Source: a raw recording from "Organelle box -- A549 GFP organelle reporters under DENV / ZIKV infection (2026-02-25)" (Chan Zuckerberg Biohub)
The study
Live A549 human lung adenocarcinoma cells, each well carrying one GFP-tagged organelle marker, were imaged every 6 h on a spinning-disk confocal in two uninfected wells, a Dengue-infected well and a Zika-infected well. With this marker there are 9 Zika, 9 Dengue and 18 uninfected fields.

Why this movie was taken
It is one field of the Zika well (D1), part of a systematic collection for comparing organelle markers across conditions; it was not chosen for what it shows and may be uneventful. Left: GFP-tagged EDC4, a P-body marker, as a maximum projection that may not span the cells' whole depth (gamma 0.7, fixed contrast, brightest parts can saturate). Right: label-free phase, one plane, reconstructed from brightfield. There are 4 frames, at 0, 6, 12 and 18 h after the first; filming began a few hours after virus was added, dose not given. Scale 0.352 µm per pixel. No channel reports which cells are infected. Cells can move, divide or detach unseen between frames. Bleaching, drift and focus are uncorrected. Fields of one well may overlap and are not independent replicates.

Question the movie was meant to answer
In a well given Zika virus, do the EDC4 signal and the cells' number, shape or phase appearance change over 18 h, and if so how, and in which cells?

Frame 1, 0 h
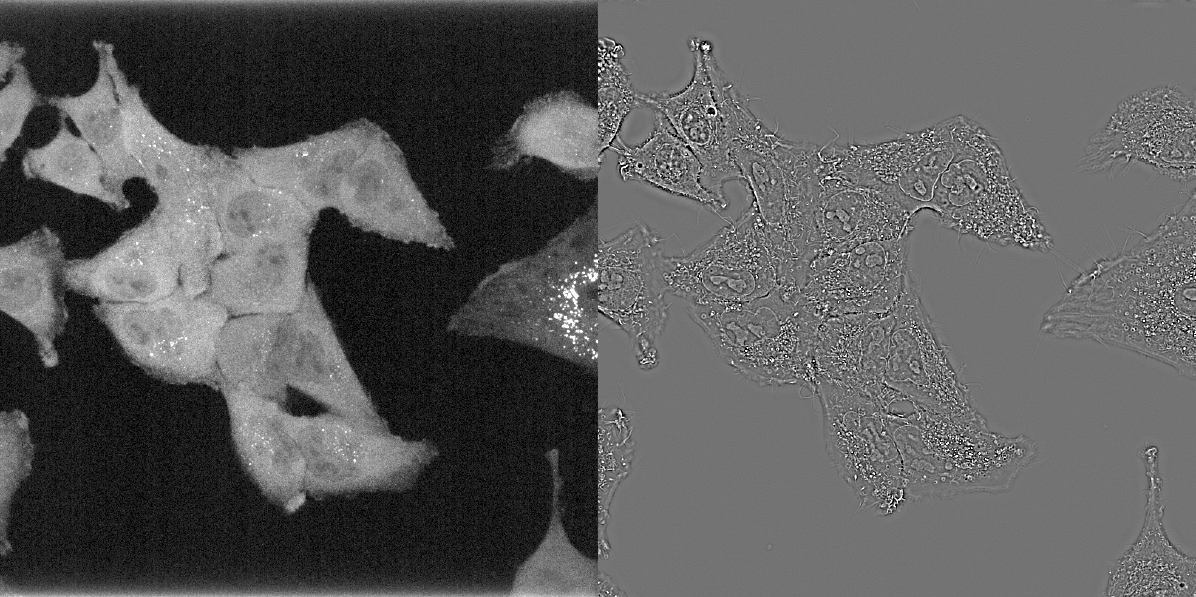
EDC4 is a scaffold of the mRNA decapping machinery. It brings DCP2 together with its activators, and part of it condenses with mRNA-protein complexes into P-bodies, exchanging with a soluble cytoplasmic pool. The movie asks whether that balance shifts in a Zika-exposed well. Flaviviruses replicate capped RNA at ER membranes, their sfRNA stalls the exonuclease XRN1, and in other work West Nile and dengue viruses reduced P-bodies or diverted their components.

Here most EDC4 is diffuse through the cytoplasm, and many cells also carry small puncta, often clustered beside the nucleus, consistent with P-bodies. Nuclei are only slightly dimmer, with darker nucleoli; cytoplasm above and below them, included by the projection, may add to that signal. Neighbours differ: some have a dozen or more puncta, others almost none. A large, spread cell at the field's edge pairs a dim diffuse pool with coarse, bright perinuclear clumps. These could be enlarged P-bodies, aggregates or autofluorescent lysosomes.

The cells form a flat, cohesive island with looser neighbours. Phase shows intact nuclei, clear nucleoli and granular cytoplasm, without widespread rounding or vacuolation. No overt damage is evident, but nothing identifies infected cells, and filming began after virus addition, so this is not an uninfected baseline.

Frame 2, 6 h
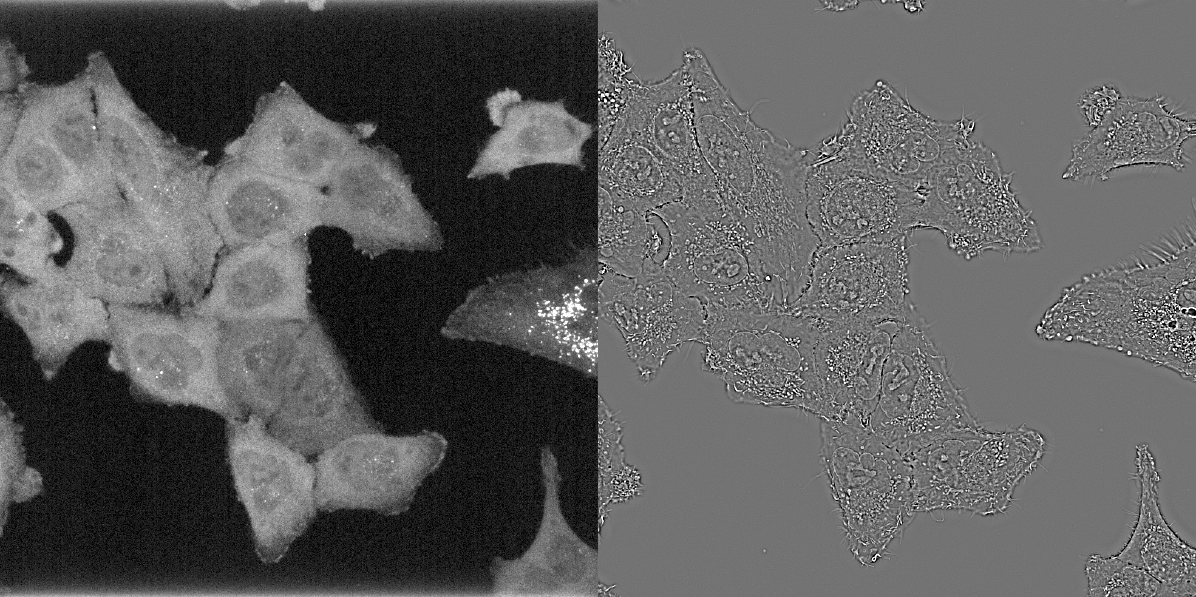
Island cells now hold less EDC4 in visible puncta, and their diffuse pool has also dimmed slightly. Bright puncta fall from about 3.9 to 1.2 per 1,000 µm² of cell, the perinuclear clusters thinning to a few mostly fainter dots, while the diffuse signal drops by about 13%. Dissolving P-bodies alone should not dim the soluble pool, so less EDC4, thinner spreading cells, bleaching or a shifted focal depth probably contributes too. Less untranslated mRNA would also leave fewer P-bodies. Viral interference is not needed to explain the dip: bright puncta also become sparser over these 6 h in three uninfected fields, which suggests a shared cause such as recovery from handling.

The large edge cell keeps its bright clumps, so they do not share this decline. That fits stable aggregates or autofluorescent lysosomes better than ordinary P-bodies, without settling it.

The epithelial cells have moved and spread, bringing those on the left into the island and nearly closing its gaps, so cells cover about 46% of the field instead of 38%. Phase shows intact nuclei and attached cells, with no widespread rounding or vacuolation, so no cytopathic effect is evident.

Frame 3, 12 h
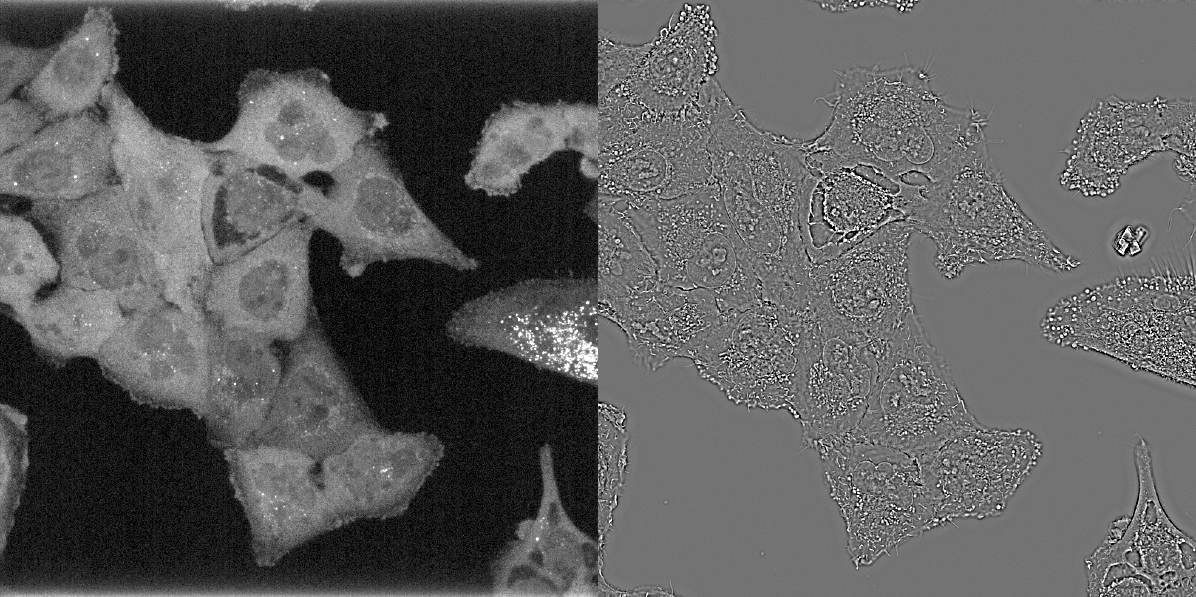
Cells in two places now show marked remodelling while most of the island stays intact. In the right part of the island, one cell's granular body has drawn inward within an outline close to the one it had at 6 h. Crescents about 4-5 µm wide separate it from a thin EDC4-containing rim, with a sharp, scalloped phase boundary. The crescents keep about a third of the body's EDC4 signal, consistent with vacuoles covered by thin cytoplasm, though out-of-focus light could contribute. One cell opening large perinuclear vacuoles is likeliest; a dying cell shrinking from its neighbours, or one cell enclosed by another, remains possible. At the lower edge, the tapered cell and possibly an adjoining one have gained EDC4-poor cavities around their nuclei, with matching phase outlines. Zika causes ER-derived vacuolation in other cells (PMC6971992), but stress or ordinary death could look similar, and infection here is unknown. Three uninfected fields show no such crescents at this time.

EDC4 puncta have partly returned, to about 2.4 per 1,000 µm², including in cells without cavities, even though the diffuse pool has dimmed further, to about three quarters of its starting level. The fall at 6 h was therefore not a steady P-body loss; recovery and different focal sampling both remain possible. The large edge cell keeps its bright clumps.

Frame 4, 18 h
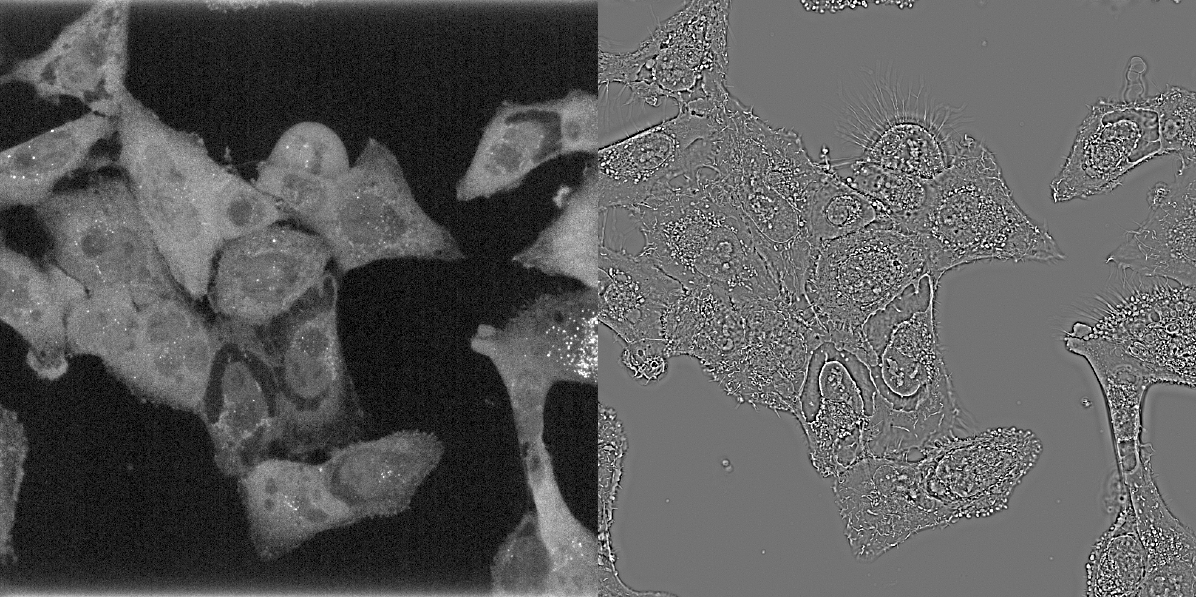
The perinuclear remodelling now involves more cells. Two lower-island neighbours, intact at 12 h, have EDC4-poor crescents partly encircling a nucleus and its nearby cytoplasm, with matching sharp phase outlines. Around them the peripheral cytoplasm has become a thin, dim sheet. A cell to the upper right has a similar crescent, and a fainter one outlines the body of the lowest island cell. Large vacuoles pushing cytoplasm apart are the likeliest reading; cytoplasm drawing in around the nucleus above a thin lamella, or one cell engulfing another, could also produce this. Zika causes ER-derived vacuolation in other human cells (PMC6971992), but infection here remains unknown.

The cell that drew inward at 12 h can no longer be recognised. The compact, granular cell below its former place lies much closer to its intact neighbour's 12 h position and is probably that neighbour, so recovery is not shown. At the island's upper edge, a spread cell has probably pulled in, leaving radiating retraction fibres around a domed body; division or stress could explain that.

Diffuse EDC4 is now about 35% below its starting level, against 13-22% in three uninfected fields. Puncta persist, including in vacuolated cells, so vacuolation does not require visible P-body loss. Those uninfected fields show no crescents and keep gaining cell cover, whereas cover here has stalled. This fits an effect of infection without proving one.

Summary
EDC4 helps assemble the mRNA decapping machinery and exchanges between a soluble cytoplasmic pool and P-bodies, so its puncta can change as mRNA translation and decay change. At 0 h most EDC4 was diffuse, with perinuclear puncta in many cells of a flat, cohesive island. By 6 h bright puncta had fallen by about two thirds, while cells spread and the island's gaps narrowed. Puncta partly returned at 12 and 18 h, but the diffuse pool dimmed throughout, ending about 35% down. At 12 h, EDC4-poor spaces, probably vacuoles, appeared around the cell centre in one island cell and in one or two cells at the lower edge. By 18 h, wide crescents partly surrounded nuclei in two more island cells and one to the upper right, with a fainter one in the lowest island cell. Another cell had drawn up into a dome with retraction fibres. Most cells stayed attached with recognisable nuclei; one large edge cell kept coarse bright clumps throughout.

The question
Partly. Perinuclear cavities or crescents emerge in a minority of cells at 12 and 18 h and are not evident at 0 or 6 h. EDC4 is depleted there, and sharp phase boundaries match. None appear in three uninfected fields or one Dengue field, while another field of the Zika well shows many vacuoles by 18 h; this links vacuolation to the Zika well, though the two Zika fields are not independent replicates. Diffuse EDC4 falls more here (35%) than in the uninfected fields (13-22%), but about as much as in the Dengue field (33%), and crowding, bleaching or focus may contribute. Bright puncta go from about 3.9 to 1.2, 2.4 and 3.1 per 1,000 µm²; the 6 h dip is shared with uninfected fields, where puncta then go on falling or stay low instead of returning. Cell number cannot be counted reliably, but cell cover rises from 38% to 51% at 12 h and then stalls at 48%, whereas the uninfected fields reach 68-87%. No widespread loss or rounding occurs. Nothing here shows which cells are infected or proves that Zika caused the changes; that needs an infection marker and replicate wells.

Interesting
First, the fate of the 12 h vacuolated island cell is unknown. The compact, granular cell near its place at 18 h is probably the intact neighbour below it (moderate confidence), so the movie does not show recovery; the cell may have collapsed, moved or been covered. Imaging every 10 min with membrane and nuclear labels would decide.

Second, the crescents separate a nucleus and its nearby cytoplasm from a peripheral rim or thin sheet. Large vacuoles are likeliest (moderate confidence), but their origin is open, and retraction above a thin lamella or cell-in-cell enclosure remains possible. An ER marker, fluid-phase dextran and a membrane label in 3D would distinguish ER swelling, macropinosomes, retraction and enclosure; staining for viral antigen would test the link to infection.

Third, the large edge cell's clumps persist while ordinary puncta fluctuate. A similar dim cell with persistent coarse clumps occurs in an uninfected field, so the state does not require Zika. Stable EDC4 aggregates or autofluorescent lysosomes are both plausible. Untagged cells, DCP1A and LAMP1 staining, and photobleaching recovery could separate these.

